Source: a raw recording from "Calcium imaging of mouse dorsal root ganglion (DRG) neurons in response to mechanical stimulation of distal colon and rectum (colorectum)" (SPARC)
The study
The authors remove mouse colorectum with its spinal nerves and T12 to S1 dorsal root ganglia (DRGs), keep them in 32–34°C Krebs solution, stimulate the colorectum mechanically and then chemically, and record calcium signals from sensory neuron cell bodies. The aim is to characterize the afferents' chemosensitivity and where their cell bodies lie.

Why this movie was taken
It is one of many routine recordings across animals, ganglia and stimuli, not chosen for what it shows. It films a T12 ganglion of a female mouse, 14.8 weeks, saline group. The stimulus, inferred from the file name, is probably graded colorectal distension (15 to 60 mmHg); onset times are not recorded. VGLUT2 sensory neurons express GCaMP6f (brighter when calcium rises); only a small share of a ganglion's neurons serve the colon. Widefield. Top: fluorescence as deposited, reduced in size. Bottom: same field aligned, each spot's rise over baseline relative to its surroundings (white 4%), lightly smoothed; it hides field-wide changes, and focus shifts, movement or debris can light it up. 175 frames, 0 to 34.8 s, one in 12 kept, so brief events can be missed. Scale not recorded; the record's frame rate does not fit this file.

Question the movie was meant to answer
Do any neurons in this ganglion change their calcium signal during the recording, and if so, where and when?

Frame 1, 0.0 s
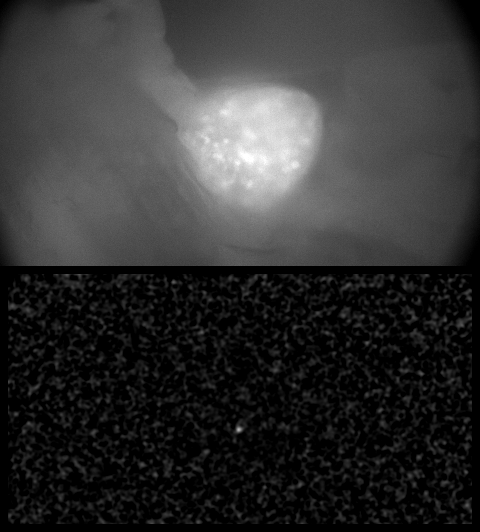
This ganglion is a cluster of sensory neuron cell bodies at the end of a nerve or root, which leaves it as a paler strand. Each neuron is pseudounipolar: one axon splits, with one branch running to a peripheral target and the other to the spinal cord. In colonic afferents, stretch of the gut wall opens mechanically gated channels at the endings. The resulting spikes also invade the soma, where voltage-gated calcium channels open and GCaMP6f brightens. The soma signal therefore reports firing that began far away in the colon. The experiment probably applies graded distension to find which T12 neurons respond; most should stay silent, since they serve skin, muscle or other viscera.

At the start the ganglion is mostly at rest. It glows far above the surrounding tissue, and a few dozen somata stand out, mainly toward the nerve-attached side and the lower middle. That steady brightness reflects reporter level, resting calcium and depth as much as activity. One compact spot already sits above its baseline, at the bright lower-middle cluster. It could be a neuron with raised calcium, through spontaneous firing or a stimulus already under way, but a slight focus or position shift at a bright cell could produce the same spot. Its time course should help separate these.

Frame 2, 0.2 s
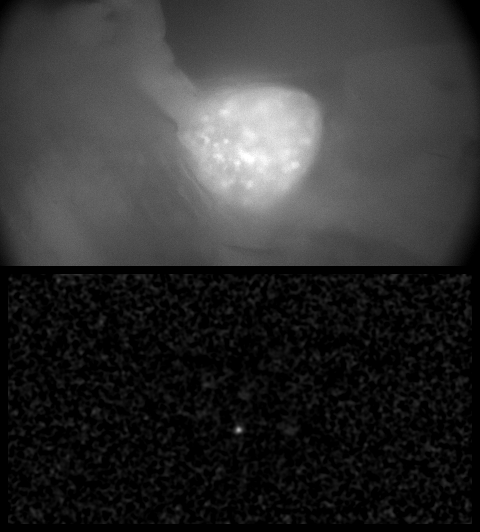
The same single soma, in the lower-middle cluster, still holds its calcium above baseline, and no other neuron has clearly joined it. Its signal stays in place and about as strong, now as a rounder, cell-sized spot, so random flicker is an unlikely cause. Persistence over 0.2 s fits a neuron that fired just before or at the start of the recording: in other neurons, GCaMP6f takes a few tenths of a second or more to fade after spikes, and further spikes would prolong it. A small, steady focus or position offset at a bright cell would also persist, so a later decay or renewed rise is the better test.

A faint, diffuse haze near the somata on the side away from the nerve barely exceeds the background, so I would not count it as a response. The rest of the ganglion shows no local calcium rise, which gives no sign yet of a recruited group of afferents.

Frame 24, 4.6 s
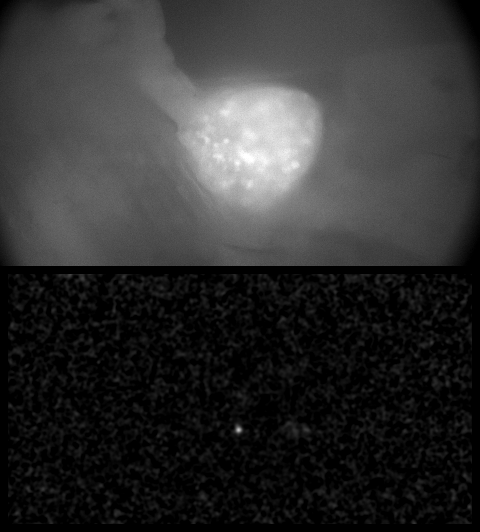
The same lower-middle neuron keeps its calcium signal raised, at roughly 4% over baseline, throughout these 4.4 s, with small wobbles but no steady decline. That weakens my earlier idea of a soma fading after a burst before the recording, since GCaMP6f in colorectal DRG neurons is fast enough to separate spikes at 4 Hz [PMC6513768]. The neuron is probably still firing, which would keep its voltage-gated calcium channels opening often enough to balance extrusion, or it is clearing calcium unusually slowly. The tissue barely moves here, so a sideways shift is an unlikely cause.

The haze around the bright somata on the side away from the nerve persists, and by 3.6 to 4.6 s a compact, cell-sized spot stands out at its outer edge, beside the ganglion's margin. It rises by only about 1%, but no other soma does the same, so it is a weak candidate for a second active neuron.

At about 2.0 s a faint streak appears for a few tenths of a second just below the active neuron. One side brightens as the other darkens, which means a thin structure slid sideways; calcium entry would not darken its flank. Something tugged the tissue briefly there.

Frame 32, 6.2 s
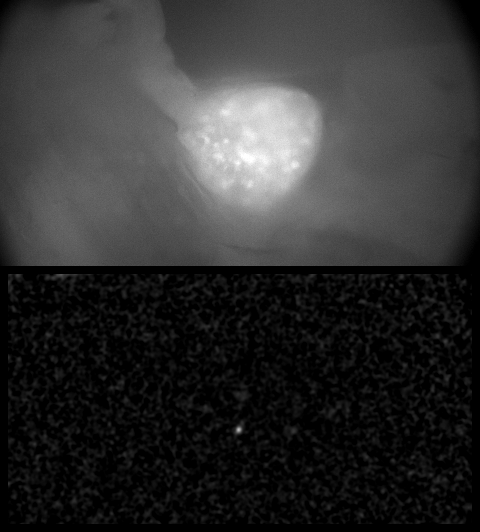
The lower-middle neuron still holds its signal above baseline, at nearly the same strength and place, so through 6.2 s it shows neither recovery nor a new rise. If this is calcium, entry and extrusion are probably close to balance, as steady firing would produce. A plateau this flat is also what a fixed focus offset or a slow drift in resting brightness would give, and this stretch cannot separate them.

The haze on the side away from the nerve, and the weak cell-sized spot at its outer edge, sink together into the background by about 5.6 s, leaving only a faint trace near one soma at 6.2 s. The compact spot is consistent with a second neuron that fired sparsely for about 2 s and then cleared its calcium; the broader haze has no cell outline and may be weak out-of-focus signal. A dim smudge on the other side of the active neuron, toward the ganglion's centre, flickers near noise level.

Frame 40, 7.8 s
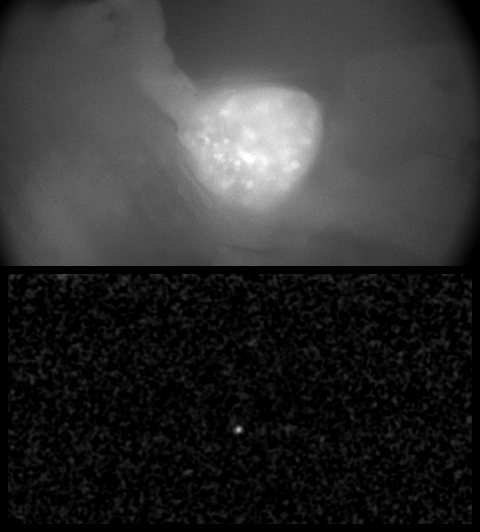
The lower-middle neuron still holds its raised signal through 7.8 s, in the same place and at much the same strength, and the rest of the ganglion stays quiet. After nearly 8 s, a single burst before the recording is an even less likely cause. If this is calcium, continued spiking probably keeps pace with extrusion. That would suit a slowly adapting afferent under held stretch, but equally a spontaneously active neuron. A lasting focus offset is still possible, as is a slow drift in this cell's resting brightness relative to its neighbours.

The faint smudge toward the ganglion's centre sinks toward the noise after about 6.4 s, and the trace near the soma on the side away from the nerve fades with it. Neither becomes a sharp, cell-sized rise in this stretch, and the weak second neuron beside the margin does not return, so these frames give no evidence of further afferents being recruited.

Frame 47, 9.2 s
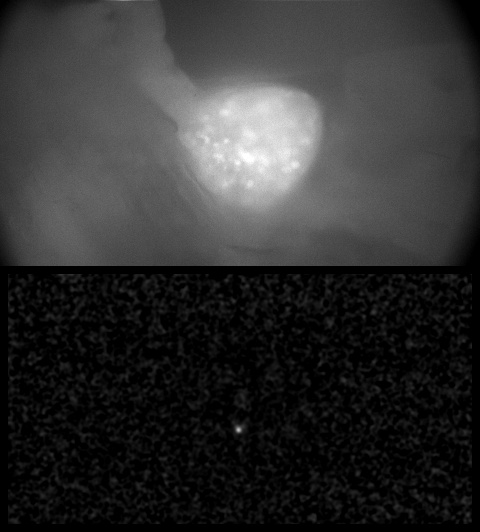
The lower-middle neuron still holds its signal above baseline through 9.2 s, in the same place and with only small wobbles. If this is calcium, continued firing is probably still balancing extrusion.

At 8.4 to 8.6 s the streak just below this neuron flashes again, about 6.5 s after its first appearance, once more bright on one side and dark on the other. A brief mechanical tug is therefore repeating at the same spot. Published colorectal work distended the gut in four 5 s steps of 15, 30, 45 and 60 mmHg [PMC6513768], so each tug may mark the start of a step, though this is a guess from timing. The active neuron's calcium signal does not change at this tug, which argues against a response tied to it.

A faint, broad patch nearer the ganglion's centre, beside a blurred bright soma, emerges at about 8.8 s and is still there at 9.2 s. It barely exceeds the background and could be weak out-of-focus signal or slight movement. No other soma responds.

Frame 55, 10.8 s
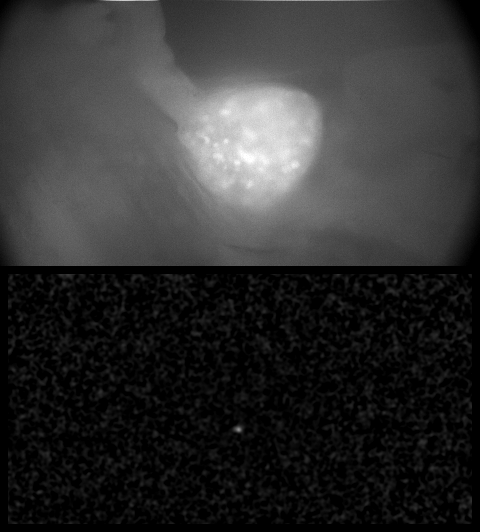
The lower-middle neuron is still above baseline, but its signal weakens a little between about 9.6 and 10.8 s, the first clear decline after a long plateau. If this is calcium, the soma is probably firing less often, so pumps and exchangers now remove slightly more calcium than spikes let in. The drop is shallow and much slower than the fade GCaMP6f usually shows once spiking stops, so firing would have slowed rather than ended. The spot looks slightly oval by 10.8 s, but over several frames its centre and width stay the same, so one soma is dimming in place rather than sliding. The somata around it keep their brightness, which makes a general focus change unlikely too.

The broad patch nearer the ganglion's centre sinks back to background by about 10 s without sharpening into a cell, which weakens the idea of a deeper neuron being recruited. No other soma responds.

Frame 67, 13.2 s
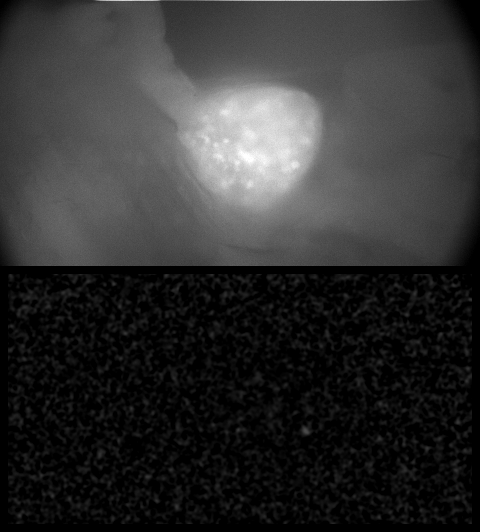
The lower-middle neuron loses more than half of its raised signal, from about 3.5% at 11 s to 2.5% at 12 s and 1.6% at 13.2 s, where it is close to the noise but not yet at rest. If this is calcium, spiking has probably slowed greatly, letting pumps and exchangers clear the soma. A decline spread over several seconds is slower than GCaMP6f's fade after an abrupt stop, so firing probably tapered off. The soma dims in place while its neighbours hold steady, so neither a fixed offset nor a sideways shift fits.

The cell-sized site beside the bright somata near the margin away from the nerve, which showed a weak rise at about 3 to 5 s, rises again from about 12.4 s and reaches about 1.5% by 13.2 s. Its return in the same place makes one intermittently active neuron more likely. A continued climb followed by decay would favour this further.

A small spot toward the ganglion's centre also brightens from about 11.2 to 12.0 s and fades. At about 0.6% it is only a weak candidate.

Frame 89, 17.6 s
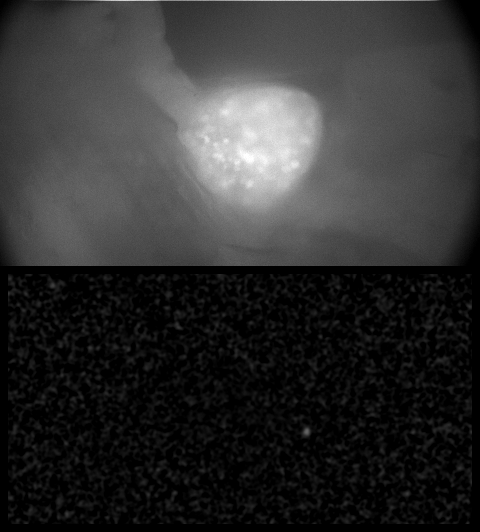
The second neuron, beside the bright somata near the margin away from the nerve, climbs quickly to almost its full signal, about 1.9% by 13.6 s. It dips to near 1.1% around 14.8 s and recovers to about 2% by 16 to 17.6 s as a compact, round, cell-sized spot. If this is calcium, spikes first bring it in over about 1.5 s, slow briefly, then hold entry level with extrusion. That suits sustained irregular firing rather than one burst.

The lower-middle neuron reaches background at about 15.5 s, ending a decline that took about 6 s.

At 15.0 s the streak below it flashes a third time, again 6.5 s after the last. From then the whole preparation, nerve included, sits displaced by a few hundredths of a soma's width, roughly toward the nerve side. A stronger distension pulling on the nerve and tissue would do this, so a pressure step probably begins here. The second neuron had risen over 2 s before it, and a shift this small hardly alters brightness at its site, so neither the step nor the movement readily explains the signal. No other soma responds.

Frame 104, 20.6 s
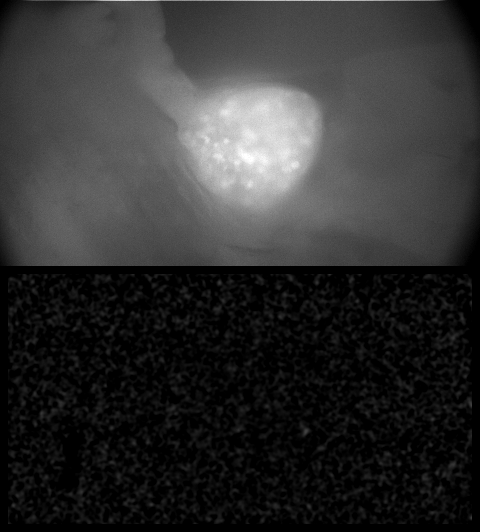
The second neuron, beside the bright somata near the margin away from the nerve, now gives up part of its raised signal. It is strongest around 17.6 to 18.0 s, weakens by 18.6 s, partly recovers around 19.2 and again at 20.0 s, and is down to about half by 20.6 s. If this is calcium, firing has probably become sparser, letting pumps and exchangers gain on entry, with the partial recoveries perhaps reflecting brief returns of spiking. They are only slightly larger than the flicker, so I would not count them as separate transients.

The displaced preparation springs back at about 19.8 to 20.0 s, 5 s after it moved, as the end of a 5 s distension step would look. The second neuron shows no jump when it does so, which further weakens movement as its cause, and its fall had already begun, which gives no sign that the pressure controls it.

The lower-middle neuron begins to brighten again from about 19.6 s, by roughly 1%, as a faint spot at its old site. It may be resuming sparse firing.

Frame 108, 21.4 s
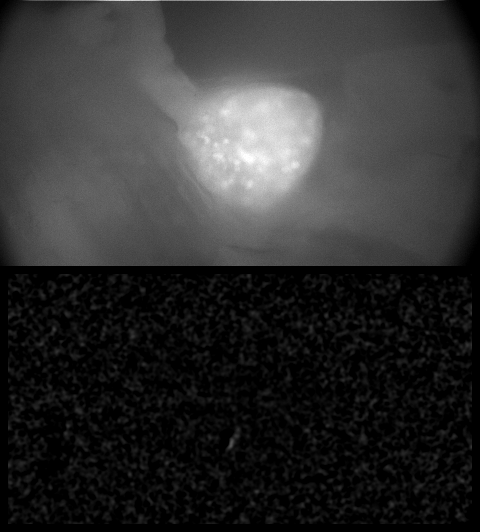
The lower-middle neuron goes on regaining its signal, about 2% by 21.0 to 21.2 s, as the second neuron loses its own. The spot is compact and sits on the first neuron's soma, so the same cell is probably firing again and refilling with calcium through its voltage-gated channels.

The narrow, slanted streak at 21.4 s is a separate event on neighbouring tissue. It lies just below that soma, brightens on one side while the other darkens, and is the fourth such flash, again about 6.5 s after the last. It reports a thin structure being pulled sideways and, by its timing, probably the start of the last and strongest distension step. The lower-middle neuron had brightened more than a second before it, so this pull did not start its signal.

The second neuron's signal lingers at 20.8 s, then sinks toward background by 21.4 s. If that was calcium, the soma has nearly cleared it. The two neurons exchange signals gradually, before the pull, so one shift is unlikely to explain both.

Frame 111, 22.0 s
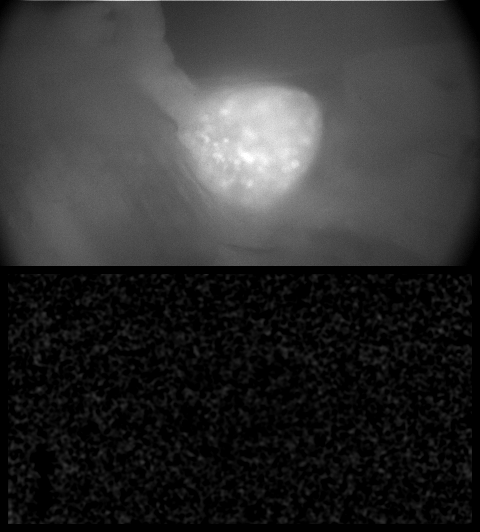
The whole preparation jumps at 21.4 to 21.6 s, farther than before but still less than a tenth of a soma's width, and stays displaced. This is what the highest pressure step should do if it pulls on the nerve and surrounding tissue. No soma answers it at once: none holds a clear calcium signal above the noise at 21.8 or 22.0 s. In colorectal afferents, published detection of a response required a 3% rise within 200 ms [PMC6513768], and nothing here approaches that.

The streak is thinner at 21.6 s and gone by 21.8 s, as expected of a brief tug. The lower-middle neuron's spot dips with the jump, but some of its rise seems to remain, so the dip may partly reflect imperfect alignment rather than a real pause in firing.

The second neuron's site, near the margin away from the nerve, reaches background by 22.0 s, completing its slow fall. Small or very brief rises could still hide in the noise, but nothing here suggests a group of afferents being recruited.

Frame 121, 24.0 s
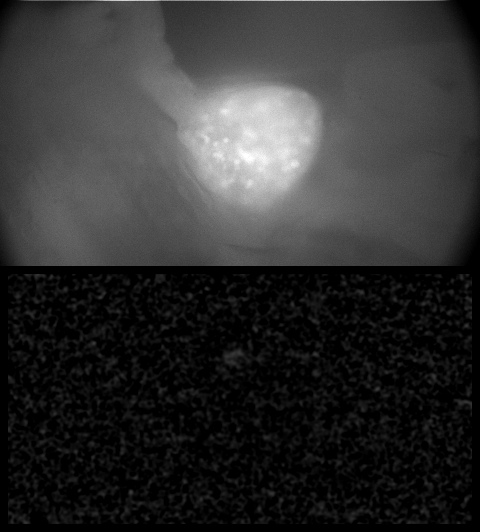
The lower-middle neuron brightens again: a compact spot appears by 22.2 s, is strongest at about 2% from 22.4 to 23.0 s, then fades through 23.6 s and is nearly lost in the noise by 24.0 s. Its centre coincides with that of the early plateau and follows the tissue although the preparation is displaced, so this is very probably the same cell and not dust on the optics. If this is calcium, a short bout of spikes opened voltage-gated calcium channels and clearance followed. It comes about 1 s after the presumed strongest distension step begins, but the cell was already rising from about 19.6 s, so it may only be resuming ongoing activity after the jolt. I would not call it a distension response.

As it fades, a broader patch emerges at the ganglion margin not far from the nerve attachment, faint by 23.6 s and clearer at 24.0 s. It spans more than one soma, has no sharp centre and appears while the preparation is held displaced, so a slight change at the ganglion's edge is the likelier cause, though a deeper, out-of-focus neuron could look similar.

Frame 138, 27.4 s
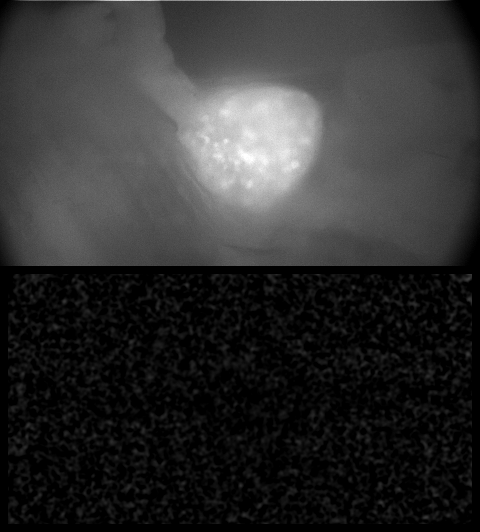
The patch at the ganglion margin near the nerve attachment proves to be a slow swell lasting about 3 s, and no other soma raises a lasting calcium signal above the noise. It stays in nearly the same place from 24.0 s, looks somewhat rounder around 25.2 s, weakens through 26.2 and 26.8 s, and is lost by 27.4 s.

The preparation springs back at about 26.4 to 26.8 s, again 5 s after it moved, so the presumed strongest distension step ends as the swell dies away. The swell came and went within or just after that displacement, while the ganglion was being drawn farther from its resting place, so tilt or strain of the margin explains it better than calcium. A deep, out-of-focus neuron firing through the step would give a similar blur and cannot be excluded, but there is no sharp onset or soma outline to support one. The lower-middle neuron sinks into the noise by about 25.4 s, with no more than a flicker near 26.4 s.

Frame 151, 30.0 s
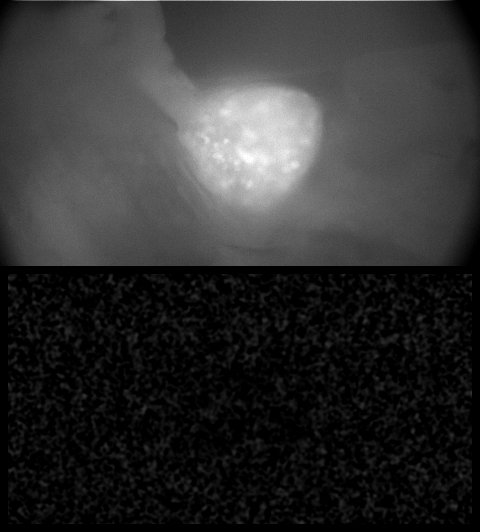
The ganglion stays at rest from 27.4 to 30.0 s: no soma at the lower-middle cluster, beside the margin away from the nerve or near the nerve attachment holds a calcium signal above the flicker. If any of the earlier signals was calcium, those cells have probably stopped firing or fire too sparsely to outpace extrusion.

This silence carries some weight, because the bright ganglion fluctuates less, relative to its baseline, than the dim tissue around it, so a compact rise of a few percent should show here. Rises in deep neurons could still be diluted by the glow of cells above them, and brief transients could fall between the kept frames. The preparation is back at its resting position with no further tug, so the distension sequence has probably ended. Quiet is then what colonic afferents should show, but it does not make the earlier signals responses, since they did not start and stop with the presumed steps.

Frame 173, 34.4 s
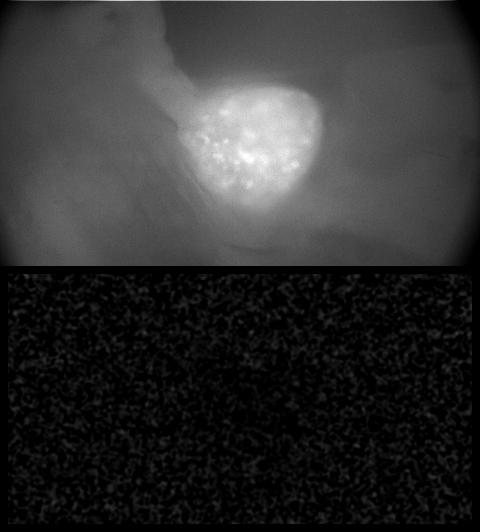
The ganglion stays largely at rest, apart from a weak, diffuse rise just inside its margin, on the nerve-attached side. It is barely visible at 31.4 s, clearest at 33.0 s, smaller by 33.6 s and almost in the noise at 34.4 s. It lies about two soma widths along the margin from the swell of 24 to 27 s, so it is probably not the same cell firing again. The preparation is still here, so this rise cannot be laid to the displacement that accompanied the earlier one. A deep neuron firing sparsely could do it, as could a slight local change in focus. At under 0.5%, with no sharp onset or soma outline, I would not count it as a response.

The two earlier candidate neurons stay silent. Near the end of the recording, the best candidates are the lower-middle neuron, with its early plateau and its weaker return from about 19.6 to 25 s, and the neuron near the margin away from the nerve. Neither shows a fast, strong transient or follows the presumed distension steps.

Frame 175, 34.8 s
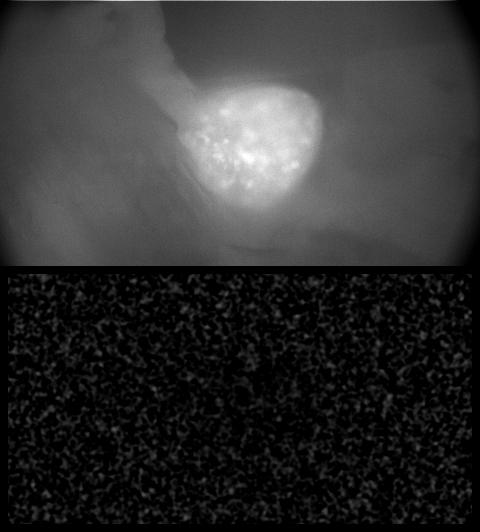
The ganglion ends the recording at rest: no soma holds a local calcium rise from 34.4 to 34.8 s, and the weak swell inside the nerve-attached margin is lost in the noise. Fine flicker strengthens everywhere at 34.8 s, including over tissue outside the ganglion, so it is not neurons firing; smoothing probably has fewer frames to average at the movie's end.

Over the whole movie, two neurons are good candidates for changing calcium: one in the lower-middle cluster (0 to about 15 s, and again about 19.6 to 25 s) and one beside the margin away from the nerve (weakly at 3 to 5 s, then about 12.4 to 22 s). Both brighten as compact spots in place while their neighbours stay steady, and the small sideways movements of the preparation cannot account for them. Four tugs at 2.0, 8.4, 15.0 and 21.4 s probably mark the distension steps, yet neither neuron starts or stops with them. The signals therefore look more like slow, perhaps spontaneous, activity than distension responses, in a ganglion where most neurons serve other targets.

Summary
A T12 ganglion houses the cell bodies of sensory neurons whose endings lie in distant tissues. When stretch opens mechanically gated channels at a colonic ending, spikes travel along the axon and invade the soma. Calcium then enters through voltage-gated channels, GCaMP6f brightens, and pumps and exchangers restore rest.

Most of the ganglion stayed quiet throughout. One neuron in the lower-middle cluster was about 4% above baseline from 0 s, held until about 9.5 s, and declined to rest by about 15.5 s. It returned at about 2% from 19.6 s, with a dip at the 21.4 s jolt and a peak at 22.4 to 23.0 s, and faded by about 25 s. A second, beside the margin away from the nerve, rose weakly (about 1%) at 3 to 5 s, rose again from 12.4 s, stayed near 2% until about 18 s and faded by 22 s. A streak below the first neuron flashed at about 2.0, 8.4, 15.0 and 21.4 s; it was a thin structure being tugged, not calcium. The whole preparation was displaced from 15.0 to 20.0 s and, farther, from 21.5 to 26.6 s. Broad swells near the nerve-attached margin (24 to 27 s and, fainter, 31 to 34 s) had no cell outline. The ganglion ended at rest.

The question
Yes, probably two neurons: the lower-middle one (0 to about 15 s, and about 19.6 to 25 s) and the one beside the margin away from the nerve (weakly at 3 to 5 s, then 12.4 to 22 s). They changed by up to about 4.5% and 2.5%, in place, while most other somata stayed within about 1%. Sideways movement as large as any seen would alter them by well under 1%. A focus change confined to one cell, or slow non-calcium brightness drift, is not fully excluded.

Neither looks like a distension response. The tugs and displacements probably mark four 5 s steps, as in a published colorectal protocol of 15, 30, 45 and 60 mmHg [PMC6513768], and neither signal starts or stops with them. No visible group of neurons was recruited. The step times are inferred from movement, not recorded, and brief, deep or field-wide changes could be missed.

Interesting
1. The tissue itself seems to record the stimulus. The four tugs are 6.5 s apart, and the last two begin 5 s displacements of the whole preparation, larger the second time. Two other distension recordings of this ganglion show four tugs at the same spacing, while a shear-flow recording shows one long displacement. Logged pressure would confirm this. High confidence in the movement, moderate in its cause.

2. Two single neurons changed slowly, over seconds, without following the steps. Other single somata did the same in the companion distension and shear recordings, so slow activity may be ongoing in this ganglion. Irregular spontaneous firing, or calcium handling without spikes, could cause it. Unstimulated recordings, axonal spike block with lidocaine, and a calcium-insensitive second fluorophore would separate these. Low confidence in the cause.

3. Resting brightness varies strongly between somata, with the brightest mainly on the nerve-attached side and in the lower middle. That the brightness differs is clear; its cause is not. Reporter level, resting calcium, depth or injury could contribute; in other ex vivo DRG work, cells strongly fluorescent without stimulation were judged likely damaged in dissection [PMC6709205]. Ratiometric imaging, optical sectioning, a viability dye and retrograde labelling from the colon would show the cause and whether colonic neurons are among them.

